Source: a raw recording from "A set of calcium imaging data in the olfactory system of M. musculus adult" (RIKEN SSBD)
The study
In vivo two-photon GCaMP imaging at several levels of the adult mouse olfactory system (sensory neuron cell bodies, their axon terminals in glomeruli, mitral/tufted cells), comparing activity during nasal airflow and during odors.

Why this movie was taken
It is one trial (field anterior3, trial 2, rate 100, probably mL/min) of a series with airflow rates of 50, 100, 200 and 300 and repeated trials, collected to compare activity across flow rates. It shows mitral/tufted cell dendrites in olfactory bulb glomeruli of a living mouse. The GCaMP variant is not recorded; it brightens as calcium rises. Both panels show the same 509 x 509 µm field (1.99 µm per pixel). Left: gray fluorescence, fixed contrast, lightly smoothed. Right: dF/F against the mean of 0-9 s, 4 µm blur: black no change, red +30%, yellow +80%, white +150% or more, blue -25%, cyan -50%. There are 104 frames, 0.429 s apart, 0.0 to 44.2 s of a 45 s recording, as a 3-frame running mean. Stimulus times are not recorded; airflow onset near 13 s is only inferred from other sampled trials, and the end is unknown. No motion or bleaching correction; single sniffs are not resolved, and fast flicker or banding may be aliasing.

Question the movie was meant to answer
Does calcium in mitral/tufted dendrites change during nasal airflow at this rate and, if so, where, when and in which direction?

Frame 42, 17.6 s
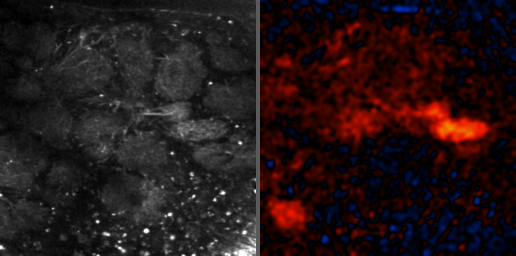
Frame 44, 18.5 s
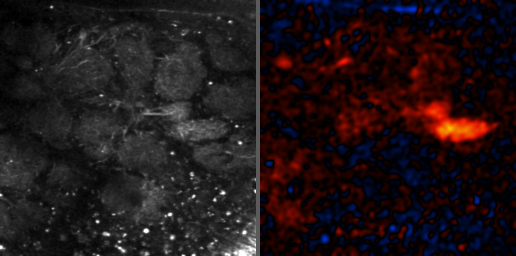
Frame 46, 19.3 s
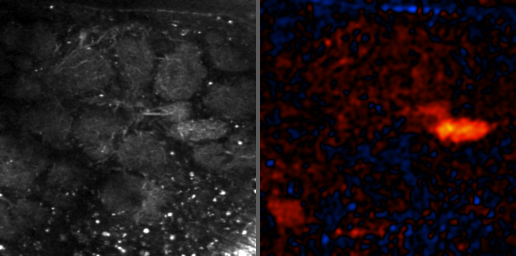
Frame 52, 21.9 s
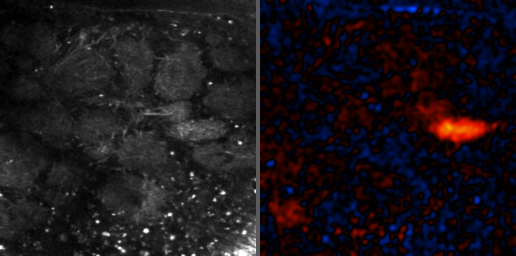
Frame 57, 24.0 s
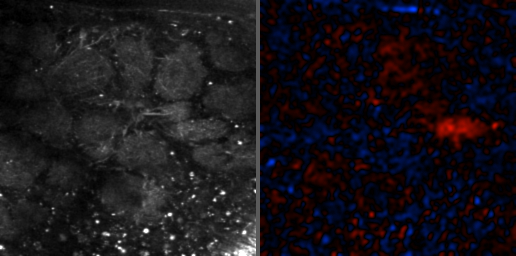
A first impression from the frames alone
Two touching glomeruli matched at onset separate into sustained and transient responders. Seen: both tufts lead at about +55% at 13.3 s. The neighbour decays to about +10-13%, while the leader keeps a sharply bounded +30-42% from about 18 to 23 s, then collapses near 24 s. Known: each glomerulus pools axons of one receptor type and has its own local inhibition. Inference: the leader's sensory neurons may adapt less to steady flow, or its periglomerular inhibition may be weaker. The contrast between immediate neighbours argues against a field-wide cause. My notes record the same split in two other trials at rate 100.

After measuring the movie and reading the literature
Touching glomeruli hold steady-airflow responses differently by flow rate
In one mouse, two touching smell-processing units start equally large responses to air blown through the nose, but at one flow rate (3 of 3 trials) one of them keeps responding about two to four times more strongly; neither keeps responding at the lowest rate and both do at higher rates, so the contrast depends on flow, though three of the four rates were seen only once.

What cannot be tested comes first: cause was not tested, and rates 50, 200 and 300 were seen once each, in one field of one mouse.

Each olfactory bulb glomerulus gathers the axons of one receptor type, so two touching glomeruli read different sensory neurons from nearly the same place. Here steady air passed through the nose, and the question was whether two such neighbours part company after a shared start.

They do. The elongated leader and the strand-bearing neighbour rise together (+87 and +85% at 13.3 s) and peak alike (+330 and +306%). By 20-23 s the leader holds about +58% and the neighbour about +19%, far outside their quiet-window differences. The split appears in 3 of 3 trials at rate 100 and the leader has the largest late signal of nine glomeruli each time. It survives surround subtraction, unclipped pixels and drift checks. Three-frame averaging limits onset comparison to about a second but cannot produce a difference lasting several seconds. The fall near 24 s is probably the end of airflow (inference).

Other rates change its meaning. At 50 (one trial) neither holds a plateau, and the neighbour outlasts the leader at 18-20 s. At 200 and 300 (one trial each) both hold: +141 vs +85% and +144 vs +108% in unclipped pixels. The ratio falls from 3.3-3.8 at 100 to 1.3 at 300. So 'sustained' and 'transient' are not fixed identities; both plateaus grow with flow, and the leader reaches about 0.4 of its rate-300 plateau at rate 100, against 0.13-0.19 for its neighbour.

Several measurements go against a simple lower threshold. The leader stays above the neighbour at 200 and 300, so a fixed difference in gain or adaptation may contribute; an earlier near match at 300 came partly from the neighbour's bright, clipped left side. The neighbour's lingering at 50 is unexplained. Absolute fluorescence changes narrow the gap. Peaks look near ceiling, and in four other glomeruli peaks do grow with flow. Late fluctuations correlate even at rate 50, so they say nothing about shared drive.

Differences in sensory input are the favoured cause, because paired glutamate and calcium imaging with odors shows output following input closely. Local inhibition and trace odor in the airstream remain open.

The nearest paper opened, PMC8059884, shows adapting and sustained glomerular responses that change with odor concentration. What is left as new is the same kind of diversity for plain airflow in one touching pair. The probable source, Iwata et al. 2017, could not be read; the file name suggests that its Fig. 1E plots this flow series. I count this as a new case of a known kind, of modest interest.

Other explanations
1. Fixed weaker adaptation or larger sustained gain in L at all rates: for, L > N in 5 of 6 movies; against, absent and briefly reversed in the one trial at 50, and the ratio falls from 3.3-3.8 at 100 to 1.7 at 200 and 1.3 at 300. As the whole story 0.15; as a contributor plausible.
2. Same flow range in both, with L's plateau compressed by the indicator at high flow: L is level at 200-300 at +141-144%, well below its +314-342% peak, so a hard ceiling is unlikely; milder compression is not excluded. 0.1.
3. Weaker periglomerular inhibition in L: untested here; published data for odors give input a large share. 0.2 as main cause of the split.
4. Slow clearance in L: at 50 L falls from +318% to about +2% by 19 s. 0.02.
5. Scattered light, motion, clipping: survives surround subtraction, unclipped pixels, drift below 0.3 px. 0.02.
6. Trace odor in the airstream rather than mechanical drive: not excluded. 0.25 that it contributes.
7. N mixes two units: N's left part exceeds its right at every rate above 50 (137 vs 94% at 300), but both lie below L at 100. 0.05 as cause of the split; it does affect the size of N's plateau at high flow.
8. Trial order or animal state differing between rates: unrecorded, one trial each. 0.15 that it shapes the 50 and 300 results.

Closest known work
PMC8059884 (nearest; passages opened): mouse glomerular glutamate and MT calcium show adapting, sustained and facilitating responses to odor that differ between glomeruli and change with concentration; glutamate and calcium indices correlate at r = 0.87-0.90. Same: units under one stimulus differ in late/early ratio, and intensity changes it. Differs: odor by inhalation, 2-4 s; higher concentration made strong glomeruli adapt more, whereas here higher flow gives more sustained signal. Left as new: the same kind of diversity, for plain airflow, in two touching glomeruli with matched onsets, across flow rates.
PMC13116878 (opened): cites Iwata 2017 and earlier work for airflow responses in about 50% of OSN glomeruli with varying amplitude and, for mitral cells, about 80% of glomeruli. Passages read do not give late plateau against flow.
PMC3027679 (passages opened): rat M/T units and LFP under deodorised airflow; slow LFP unchanged by flow without odor; no glomerular imaging.
PMC8691435 (passages opened): honey bee glomeruli respond tonically to clean air at two speeds. PMC13596557 (passages opened): moth antennal-lobe neurons have sustained or transient wind responses, and a neuron's type can change with wind speed. Analogous idea, non-homologous insect circuits.
PMC4585128 (opened, no matching passage).

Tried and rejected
Linearised traces for nine glomeruli in six movies; registration and drift; clipping per subregion; surround subtraction at 0.7; offset subtraction (0.005 of full scale); subregions of L and N; quiet windows for L-N; decay times (100_2: 50% of peak at 16.26 s for L, 15.77 s for N, so separation starts in the first fall); and, added on review, unclipped pixels only, rank and recruitment fraction over nine glomeruli.
Withdrawn on review: that L and N match at 300; that N is a typical glomerulus; that shared late fluctuation supports a common drive; that onset peaks are flow-independent across the field; that every trace is at baseline by 25 s.
Averaging: the supplied 3-frame (about 1.3 s) mean blurs onset order, so 'matched at onset' is limited to about that resolution, but cannot make a split lasting several seconds. A single optical plane could include out-of-glomerulus dendrites. Not done: unaveraged frames (not supplied) and trial 200_2 (movie limit reached).

